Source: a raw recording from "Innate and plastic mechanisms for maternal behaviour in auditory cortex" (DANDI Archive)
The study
The authors image calcium in excitatory or inhibitory neurons of the auditory cortex of female mice while playing pure tones, recorded pup distress calls, and calls morphed to be faster or slower. They ask how much of the cortex's sensitivity to pup calls is innate, and how experience with pups and oxytocin shape it.

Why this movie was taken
Mouse NV119 (C57BL/6) is a pup-naive virgin female never co-housed with pups, a control for hearing calls under the microscope on three consecutive days; this is day 3. Pup calls with changed inter-syllable interval were played; the session label names calls 61f and 71b, but sound times are not stored. One grey panel shows in vivo two-photon imaging of a calcium indicator (type not recorded) in excitatory neurons; a cell brightens as calcium rises with firing. The clip is raw frames 233-466 of 1220, 3.9 frames per second, 0 to 59.14 s of clip time. It is a running mean of 3 frames (0.8 s), which blurs fast changes, with light smoothing, fixed contrast and gamma 0.7. Motion and bleaching are not corrected; scale is not recorded; the picture may be rotated or mirrored.

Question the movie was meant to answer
Which excitatory neurons, if any, change their calcium signal while tempo-morphed pup calls are played to a pup-naive female, and when?

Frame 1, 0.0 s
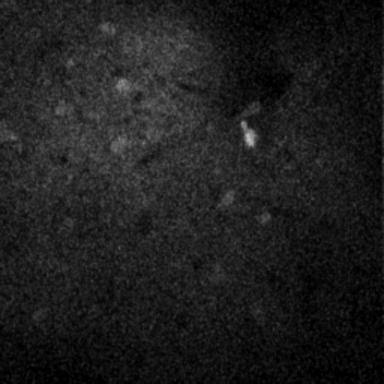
Excitatory neurons of the auditory cortex are at a low calcium baseline here, with only a handful of cell bodies standing out from a faint haze of neuropil, the mesh of dendrites and axons between them. When such a neuron fires, calcium enters through voltage-gated channels and binds the indicator; the soma brightens within a fraction of a second and fades more slowly as calcium is pumped out. In auditory cortex generally, sound arrives through the thalamus, local inhibition curbs the response, and many excitatory cells fire sparsely. The experiment asks whether any of these cells, in a female without pup experience, respond to pup calls whose syllable spacing has been altered.

One compact cell with a short stub, probably a proximal dendrite, far outshines its neighbours. It may be firing, but one frame cannot separate that from heavy indicator expression, chronically high calcium in an unhealthy cell, or autofluorescence. The other visible somata are dim, as expected of quiet neurons, and still quieter ones may be invisible. The dark zone beside the bright cell is probably the shadow of an overlying blood vessel, so dimness there need not mean inactivity. Whether a call is playing now is unknown.

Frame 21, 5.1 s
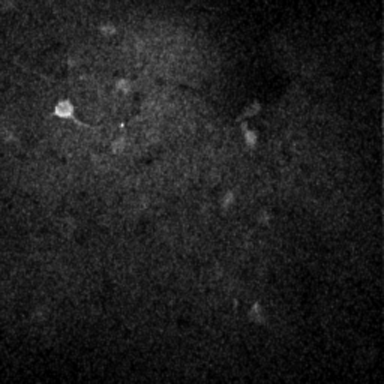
One excitatory neuron fires twice here, most likely a weak burst and then a much stronger one, while a few other cells fire smaller, separate transients. This cell was among the dim ones at the start. Its calcium rises modestly by 1.5 to 1.8 s, sinks back over the next two to three seconds as calcium is cleared, then jumps between 4.4 and 5.1 s. Its soma lights as a ring around a darker nucleus, which indicates an indicator kept out of the nucleus, as in a healthy cell. A curved process, probably a dendrite, lights with it. A bright point farther along may be the same process re-entering the focal plane, or another cell's bouton.

Before the strong burst, a soma at the far edge of the field brightens by about 3 s, and the soma below the initially brightest cell more than doubles its signal near 3.6 s, with a faint process reaching upward from it. A more distant cell brightens modestly by 5.1 s. These staggered rises fit sparse firing better than one shared volley. The initially brightest cell loses nearly half its signal, so decaying calcium now explains it better than autofluorescence alone. Without sound times, no burst can be called a pup-call response.

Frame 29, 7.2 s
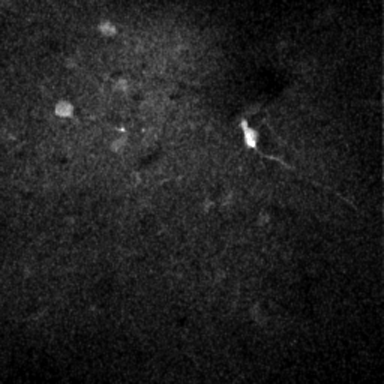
The neuron beside the probable vessel shadow, the brightest cell at the start, now fires a strong burst. Its soma stays dim through 6.4 s, jumps by 6.9 s and is brighter still at 7.2 s, with its stub and a long thin process lit as well. Spikes spreading into a dendrite and opening calcium channels there would explain this, though the process could be an axon. This second rise makes autofluorescence or chronically high calcium unlikely as its main signal.

The cell that fired earlier is clearing its calcium: its process fades from view first, while the soma declines over about two seconds. Its ring has filled in, so healthy nuclear exclusion is less certain than I said; the focus may have moved off the nucleus. Fine profiles coming and going elsewhere also suggest a small focus shift, but this alone would not readily explain one soma's large jump. Another cell brightens modestly and gradually. The two strong bursts are about two seconds apart, so these cells did not fire together; whether either followed a call remains unknown.

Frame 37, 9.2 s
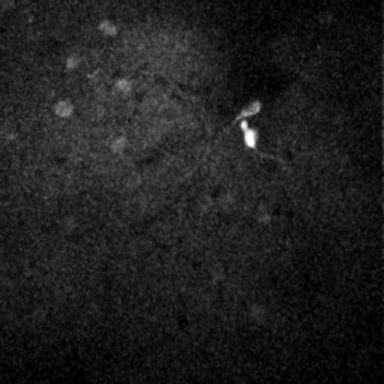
A second excitatory neuron, touching or nearly touching the strongly active one at the edge of the probable vessel shadow, now raises its calcium. Its elongated soma is barely detectable at 7.2 s, roughly triples by 7.9 s, eases back, then climbs to about twice that level by 9.2 s, when a tapering process also lights. Two successive bouts of spiking would fit. Spillover from its neighbour is unlikely for the second step, because that cell is already dimming as this one climbs. The pair may share input or be connected, but their rises are staggered and adjacency alone shows neither.

The first bright soma passes its peak near 8.4 s and starts to clear, while its long process fades sooner, probably because thin processes clear calcium quickly. The cell that fired near 5 s keeps declining.

Another neuron, above that ring-shaped cell and lit most strongly at one edge, fires briefly: its signal rises about fourfold from 7.2 to 8.2 s and has fallen about halfway back by 9.2 s. The abrupt rise and graded fall fit a calcium transient better than refocusing, because neighbouring dim somata change little. Activity remains sparse, and its relation to the calls unknown.

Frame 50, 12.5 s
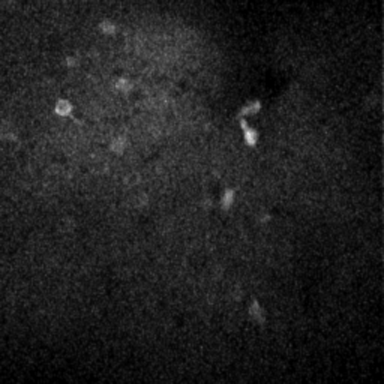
Three separate excitatory neurons raise their calcium within about 1.5 s while the earlier active pair recovers. A soma below the pair, barely detectable through 10.8 s, is clearly bright by 11.5 s and stays up. A more distant cell, faint and fading until 11.5 s, rises at 12.0 and 12.5 s. The ring-shaped neuron, apparently the one that fired near 5 s, declines until about 11.5 s, edges up at 12.0 s and then jumps, with a short process lit, which fits another burst. Its dark centre is back, restoring support for nuclear exclusion.

The elongated partner also pauses in its decline, regaining about a fifth of its signal between 11.0 and 11.8 s, probably through a few added spikes, before falling again. So four cells change within the same second or so. Shared input, perhaps sound-driven, could recruit scattered cells this closely, but so could spontaneous network activity or chance. A focus shift may contribute to the dimmer rises, though several neighbours hold steady.

The brightest soma now dims visibly after its process faded, over seconds, as expected of calcium clearance without comparable new firing.

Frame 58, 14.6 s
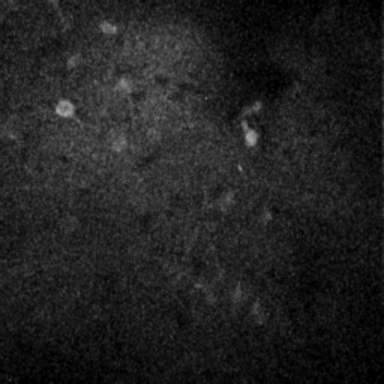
Most of the recently active excitatory neurons return toward baseline, while the ring-shaped neuron probably fires again. The soma below the pair falls steadily from 12.5 s and is faint by 14.3 s, the more distant cell fades alongside it, and the pair's elongated member dims more than its compact partner. Calcium pumping and buffering without much new spiking would explain these declines.

The ring-shaped neuron also dims until 14.3 s, then brightens abruptly at 14.6 s with its process visible again. A new burst fits that step, about two and a half seconds after the last.

The tissue plane is probably shifting a little too: a thin process appears at the field's edge by 13.3 s and stays, dark streaks that may be capillaries sharpen, and several faint profiles emerge near the distant cell by 14.3 s. The neuropil haze brightens by about a tenth at the same time, through refocusing or diffuse input, which cannot be separated. Steady somata change by less than a fifth, however, so drift can exaggerate faint changes but not make the ring cell's jump. The shift also follows the three rises near 12 s, so it does little to explain them.

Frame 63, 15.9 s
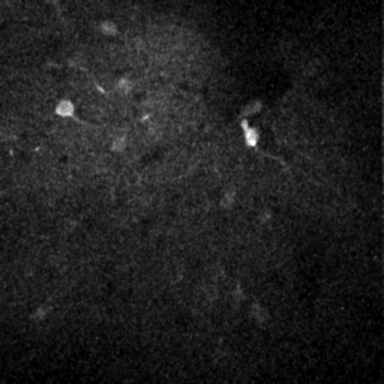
The ring-shaped neuron builds its burst further, then the compact neuron beside the probable vessel shadow fires strongly again, about nine seconds after its last large rise. The ring cell's calcium climbs from 14.6 to about 15.4 s, with its process lit progressively farther out, then has lost about a quarter by 15.9 s. This sustained climb supports the new burst suggested earlier. The compact cell rises slightly at 15.6 s and jumps at 15.9 s, with its stub and long process lit, as expected if spiking opens calcium channels there too. Its elongated partner shows no comparable rise, so neighbours need not fire together. As near 5 and 7 s, the ring cell leads, but two sequences cannot show a connection.

Other elements join within the same second. A faint soma far from both cells rises abruptly from 15.6 s. Two bright points beyond the ring cell light together from about 15.1 s, as boutons or dendritic stretches of one neuron would, and two short segments nearer the dim somata begin to brighten at 15.6 s. A soma at the field's edge nearly doubles by 15.1 s, though the moving plane may account for that one. A broader volley is possible; whether a call drove it remains unknown.

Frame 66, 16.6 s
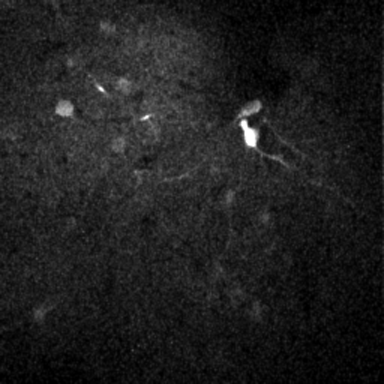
The compact neuron's calcium keeps climbing until its soma reaches the display limit by about 16.4 s, and its elongated partner now follows. The partner stays dim through 16.1 s, edges up by 16.4 s and is clearly brighter at 16.6 s, tapering process included. It therefore did not stay silent but lagged by about 0.7 s. It also rose after the compact cell near 7 to 9 s, so a shared drive or a connection is more plausible, though two staggered sequences prove neither.

The ring-shaped neuron dims over the same interval and its process fades, consistent with calcium clearance after its burst.

The two short segments near the dim somata flare together to about ten times their resting signal, peaking near 16.4 s, while a curved process between the active cells and a thin one beside the pair also appear. The nearby steady somata change by only about a tenth. Calcium entering active dendrites or axons, some from cells outside the plane, explains such a large, matched flare better than refocusing, although the thinnest profiles remain sensitive to small plane shifts. With the faint distant soma still up, this is a wider episode of activity than the two or three bright cells suggest.

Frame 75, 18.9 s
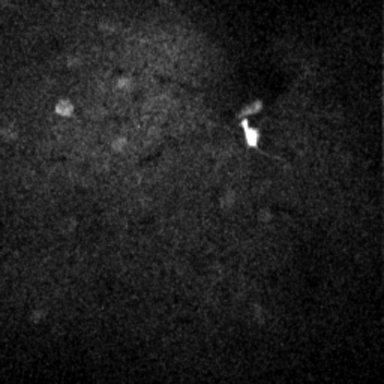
The active pair is now recovering, with no new strong burst in view. The compact neuron's long process is still well lit at 16.9 s, then fades and shortens through 18.9 s. Its soma remains at the display limit, so any early somatic decline is hidden. The elongated partner peaks near 17.2 s and loses more than a third of its signal by 18.9 s. Calcium clearance without comparable new spiking would explain this, with thin processes losing signal first because of their high surface-to-volume ratio.

The two short segments decline in step, to about half by 17.2 s and close to background by about 18.5 s. Such a graded, matched fall is what clearance from small processes predicts, and fits the firing interpretation of their flare. The curved process and the thin one beside the pair also fade, and a faint ring-shaped profile emerges near 17.9 s; for these weaker profiles a small focus shift remains possible.

The ring-shaped neuron does not simply recover: its calcium rises by about 40 percent between 16.9 and 17.7 s with a short process lit, then eases. Its neighbours do not show a matching step, so a small burst is the likeliest cause.

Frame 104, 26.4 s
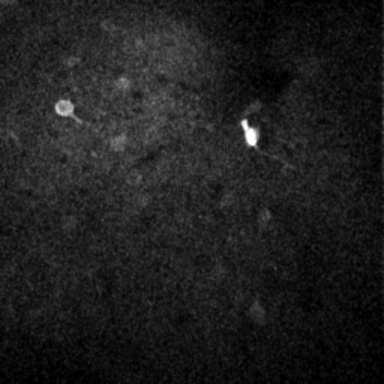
The network is mostly quiet until the ring-shaped neuron fires again, but the compact neuron fires one further bout on the way. The ring cell's calcium falls gradually from about 20 s until the soma is barely above the neuropil at 25.1 s, then jumps by 26.4 s with its short process lit. The slow fall fits calcium clearance, perhaps prolonged by a few spikes, and the abrupt step fits a new burst about eleven seconds after its last strong one. Two dim somata nearby hold roughly steady, so refocusing is unlikely to explain the jump.

The compact soma sags slightly below the display limit until about 22 s, then brightens again by 23.6 s. Its stub gains about 40 percent and its long process is relit several-fold in the same second, so renewed spiking explains this better than focus drift. No ring-cell burst precedes this bout. Soma, stub and process then decline until about 26.1 s and are just turning up again at 26.4 s.

The elongated partner sinks almost to background and shows no rise after the 23 s bout, as expected without comparable new spiking. Sound timing remains unknown.

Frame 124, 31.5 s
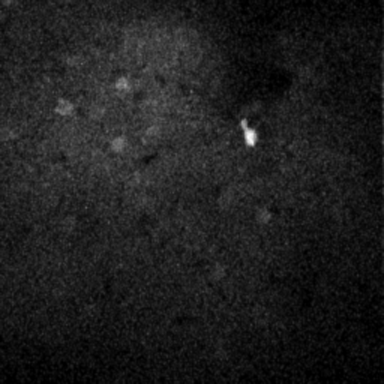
The active neurons now clear their calcium and the network goes quiet, after one further bout in the compact neuron. Its stub gains nearly half its signal between 26.1 and 27.4 s, its long process brightens by 27.1 s, and its soma returns to the display limit; the process is then almost gone by 28.2 s. Renewed spiking fits all three, though saturation hides the size of the somatic rise. The compact cell therefore starts within about 0.3 s of the ring-shaped neuron, close enough that shared input is at least as plausible as one driving the other. The elongated partner stays faint, so it was not clearly recruited this time.

The ring cell loses its process by 28.2 s and its soma keeps fading, with no new burst. The compact soma outlasts its process, and only by 30.7 to 31.5 s do it and its stub drop visibly below the display limit. Two dim somata near the ring cell hold steady, so general bleaching or defocus is unlikely to explain these declines. A distant soma also fades, through clearance or a small focus shift.

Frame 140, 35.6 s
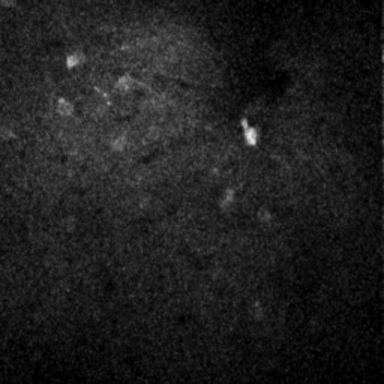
The excitatory network stays quiet for about three and a half seconds, then at least three separate cells fire within about half a second. Until about 35.1 s the compact neuron and its stub keep dimming, as calcium clearance without much new spiking would predict.

Between 35.1 and 35.6 s, a soma barely above the neuropil in the dim group across from the compact neuron brightens about fivefold, its signal strongest at one edge. The compact neuron regains about two thirds of its remaining signal in the same half-second, and the soma below it rises nearly fourfold from near background. Somata that stayed silent earlier do not change comparably, so general brightening or refocusing cannot account for three such large, near-simultaneous rises.

Thin processes light at the same time: a beaded one, perhaps an axon with boutons, and a curved one beside a dim soma. A bright point also appears on the edge of the ring-shaped neuron, whose own body rises only slightly. These may belong to active cells partly outside the plane, with a small focus shift possible. Shared input, including a sound, could recruit these cells together, but so could spontaneous network activity. Without sound times, none can be linked to a call.

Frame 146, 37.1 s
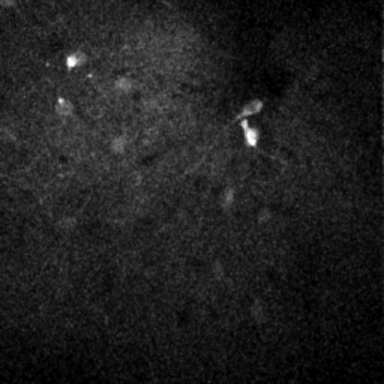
The group burst builds, and the pair's elongated member joins it late. The compact cell's soma and stub swell toward the display limit by about 36.6 s and its long process lights, then weakens by 37.1 s. The elongated partner is barely detectable until about 36.4 s, then climbs through 37.1 s, lighting its tapering end and a long, thin process, probably a dendrite invaded by spikes and calcium. Its darker centre fits nuclear exclusion of the indicator. This is a third compact-first sequence, but the lag is now about 1.3 s, against 0.5 to 0.7 s before. So long and variable a delay argues against a single fast synaptic relay; loosely shared drive or longer network paths would fit better.

The edge-bright soma across the field peaks near 36.6 s at about ten times its starting signal. The soma below the pair peaks near 36.1 s, with a curved process lit between it and the compact cell until about 36.4 s, and then declines. The bright point on the ring-shaped neuron's edge peaks near 36.4 s while the cell body barely changes, so it probably belongs to another cell's process or a local calcium entry. Any call timing remains unknown.

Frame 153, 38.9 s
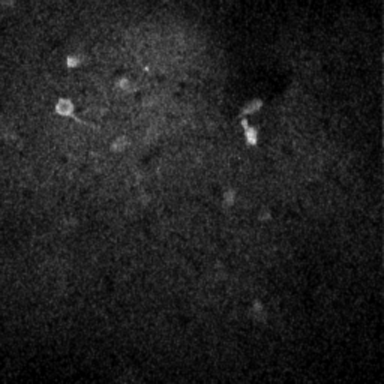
The ring-shaped neuron fires a new burst while the adjacent pair and the edge-bright soma recover. Its soma is dim through 37.9 s, edges up by 38.4 to 38.7 s, then jumps by 38.9 s, with calcium filling a ring around the dark nucleus and a tapering process, probably a dendrite. The burst comes about twelve and a half seconds after its last clear one. This time it follows the pair's burst, by about three seconds, so the earlier order in which it led is unlikely to be a fixed sequence.

The elongated partner's long process is still lit until about 37.6 s, then fades before its soma dims; the compact cell drops more slowly. The edge-bright soma declines steadily, as calcium clearance would predict.

The bright point on the ring cell's edge fades gradually over about two seconds, as calcium clearing from a small compartment would, and is nearly gone before the cell itself fires. A new point appears elsewhere as the ring cell brightens. The steady neighbouring somata argue that refocusing does not explain the jump. A distant dim soma also emerges, through modest firing or refocusing.

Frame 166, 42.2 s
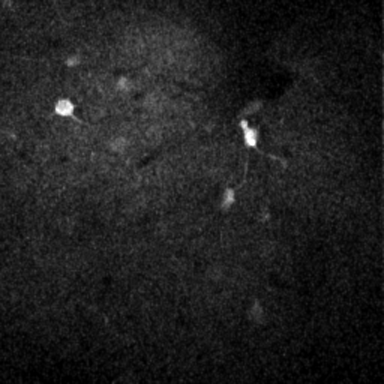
The ring-shaped neuron fires repeatedly, and then the compact neuron and the soma below the pair fire almost together. Calcium in the ring cell builds to 39.4 s, partly clears by 40.5 s, then climbs again to near the display limit by 41.7 s with its process relit, which fits a second burst. Two dim neighbouring somata stay fairly steady, so refocusing is unlikely to explain this.

The compact cell gains about a fifth between 38.9 and 39.7 s, just after the ring cell's first burst, probably through a few spikes. It then declines, turns up at about 41.5 s and jumps by 42.2 s with its stub and long process lit, about half a second after the ring cell's second rise. The lower soma brightens in nearly the same step, along with a thin curved process running between the two cells. That process lit with the lower soma near 36 s and did not when the compact cell fired alone, so it most likely belongs to the lower cell. It shows no synapse, and shared input could recruit both. The elongated partner is still dim, though it has lagged before.

A bright point and short segments near the ring cell light with its first burst and fade by about 40.5 s, as brief calcium entry would. Any link to calls remains unknown.

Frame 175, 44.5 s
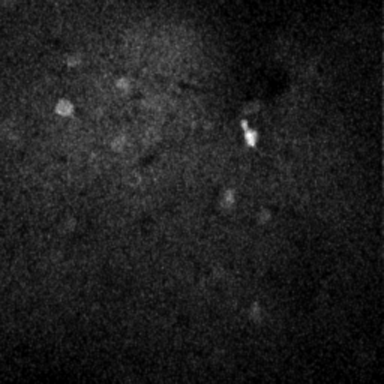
The recently active excitatory neurons now clear their calcium together, with no clear new burst in view. The ring-shaped neuron falls steadily from near the display limit at 42.2 s to a moderate level by 44.5 s, and its process fades along the way. The soma below the pair also declines. The compact neuron's long process is nearly gone by about 44 s, while its soma stays bright, as expected if thin processes lose calcium faster than the cell body.

The elongated partner does not follow this time: it stays dim for more than two seconds after the compact neuron's jump, well beyond its earlier lags of about 0.5 to 1.3 s. The compact-first sequence is therefore not obligatory, which fits occasional shared drive or a weak connection better than a reliable one.

The curved process is lost between 42.5 and 43.0 s while the lower soma is still bright, most simply because so thin a process clears its calcium fast. A faint ring emerges by 44.5 s across from the pair, probably a quiet cell entering focus.

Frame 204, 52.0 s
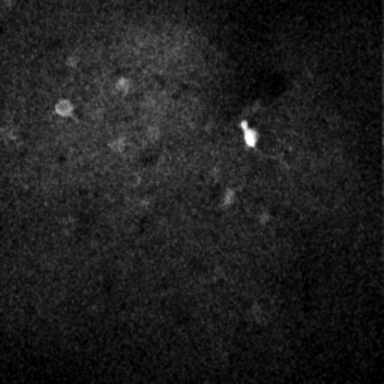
The compact neuron clears its calcium for several seconds and then fires twice, with a smaller burst in the ring-shaped neuron near each. The compact soma falls steadily until 48.1 s. By 49.2 s it has jumped to the display limit with its long process lit. The process is lost by 50.7 s while the soma dims only slightly, then stub, soma and process brighten again from about 51.2 s, which fits renewed spiking before calcium had cleared.

The ring cell sinks to 47.1 s, rises with its process at 48.1 s, declines, then rises again by 52.0 s. It leads the first compact-cell burst by about half a second but follows the second by nearly a second. With the order reversing, intermittent shared input fits better than a fixed chain. The soma below the pair rises slightly near 48.4 s and more than doubles near 52.0 s, the second too large for drift alone.

Two small points far beyond the ring cell light together from 48.4 to 49.7 s, at the same places as near 15.5 s, so they are probably parts of one neuron's axon or dendrite. The elongated partner stays faint, again failing to follow. A distant soma gradually fades. Whether calls drove any of this remains unknown.

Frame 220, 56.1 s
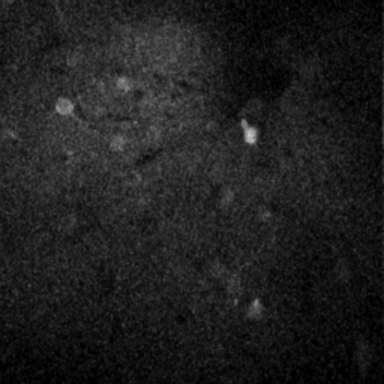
The compact neuron and the soma below the pair clear their calcium, and a distant soma brightens at the end, probably by firing. The compact cell's long process is nearly gone by 52.7 s, while its soma and stub fall steadily through 56.1 s, so the bout at 52.0 s was not followed by comparable spiking. The elongated partner again fails to follow.

The ring-shaped neuron dims until about 54.8 s, then recovers slightly by 56.1 s with a thin process visible. Its filled centre and the sharper dark streaks nearby suggest refocusing, so a small burst is uncertain.

A short process with a bright tip appears near the ring cell at 54.0 s and fades over the next two seconds, through brief local calcium entry or the moving plane. The distant soma is barely detectable through 55.3 s, then stands out at 56.1 s. Faint profiles emerge around it in the same step, so focus drift may inflate its rise, and no call can be assigned.

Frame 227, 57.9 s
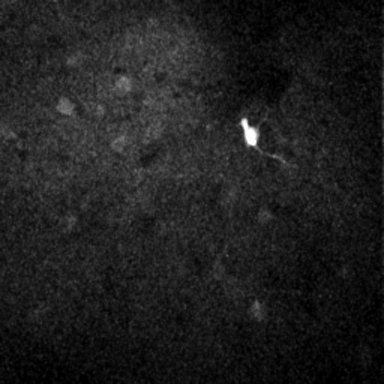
The compact neuron fires another strong burst, about six seconds after its last bout. Its calcium keeps falling until about 56.8 s, then rises by 57.3 s and builds to the display limit by 57.9 s, with its stub and long process lit progressively farther. This fits a train of spikes adding calcium faster than the cell clears it. Refocusing alone is unlikely, since neighbouring somata stay level or dim.

The ring-shaped neuron declines over the same interval and loses its thin process, so it shows no clear burst leading this one; that further weakens a fixed chain between the two cells. The elongated partner remains faint, although a thin process beside the compact cell appears at 57.9 s and could belong to either.

The distant soma loses only about a third of its signal by 57.9 s, after rising about fivefold near 56 s. Such a fast rise and slow, graded fall is the course of a calcium transient, so firing is its likelier cause. The faint profiles around it also fade, and a steady soma nearby dipped briefly, so a small plane shift may have added to it. No call can be assigned to the new burst.

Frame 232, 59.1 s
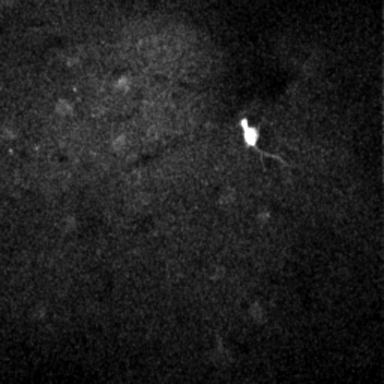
The compact neuron's burst peaks and begins to clear. Calcium is visible farthest along its long process at about 58.1 to 58.4 s, with a faint distal stretch lit, then only the nearer part remains by 59.1 s. Its soma and stub stay at or near the display limit, as expected if the larger cell body clears calcium more slowly, though saturation hides any early decline. A short side branch near the base of the process emerges by 58.6 s and persists while the distal part fades, which fits a moving focal plane better than new firing.

A thin process between the cells disappears and a tapering one appears far from the pair, so some drift is likely. The two small points far beyond the ring cell, lit together near 15.5 and 49 s, return together by 58.9 s; their third joint appearance favours activity in one neuron's process over chance refocusing. One dim soma fades while another brightens at one edge, too ambiguous to call firing. The elongated partner again shows no clear somatic rise.

The clip ends with sparse, repeated bursts in a few neurons; without sound times, none can be called a response to tempo-morphed calls.

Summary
Excitatory neurons of this auditory cortex field fire sparsely: most somata stay near a dim baseline while a few burst repeatedly. Spiking opens calcium channels, calcium brightens the indicator within a frame or a few, and pumps and buffers clear it over seconds, usually faster in thin processes than in somata. The ring-shaped neuron bursts near 5, 12.3, 15, 26.4, 39, 41.5, 48 and 52 s, with smaller rises near 1.5 and 17.5 s. The compact neuron beside the probable vessel shadow bursts near 7, 16, 23, 26.6, 35.6, 42, 48.6, 51.2 and 57.3 s. Its elongated partner rises after it near 8-9, 16.6 and 37 s but not after the other bursts. The soma below the pair rises near 3.6, 11.5, 35.6, 42.2 and 52 s, and the edge-bright soma near 8 and 35.6 s. Several cells and processes join together near 15-17 and 35-37 s. Between roughly 28 and 35 s the network is quiet. Steady somata change by less than about a fifth, so drift cannot make the several-fold rises, but it leaves faint changes uncertain.

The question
The movie answers this partly. It shows which neurons change and when: mainly the compact and ring-shaped neurons, with fewer rises in the elongated partner, the soma below the pair, the edge-bright soma and a few dim cells. The ring-shaped neuron is active at 14.6 s; at 35.6 s the compact, edge-bright and lower cells start together; the ring-shaped, compact and lower cells are bright at 42.2 s; the compact neuron bursts alone among the clear cells at 59.1 s; and 31.5 s shows the quiet state. Because sound times are not stored, the movie cannot show whether any burst follows a call, depends on tempo or is spontaneous. It also cannot test the effect of pup experience without comparison animals.

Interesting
The elongated partner follows the compact neuron three times, by about 0.5, 0.7 and 1.3 s, then stops following. In another recording of the same field that day, each of the two cells also fires without the other. A fixed connection is therefore unlikely, and intermittent shared input or chance fits better. Faster imaging with single-cell stimulation would test this.

The compact soma stays bright for many seconds after 16 s, largely because new bouts near 23 and 26.6 s arrive before calcium has cleared. At rest it looks nearly filled, which can accompany impaired responses when the indicator enters the nucleus [PMC9699699]. Yet a dimmer interior appears as it brightens at 15.9 and 57.3 s, so at least partial exclusion is possible. A z-stack and a wider intensity range would settle this.

At 42.2 s the compact neuron and lower soma brighten together with a process running between them. The process lights with the lower soma at 36 and 42 s, and faintly at 3.6 s when the compact cell is fading, but not with the compact cell's separate bursts. It therefore probably belongs to the lower cell; whether it contacts the compact cell is unknown. Volume imaging, tracing and paired recording would test it.

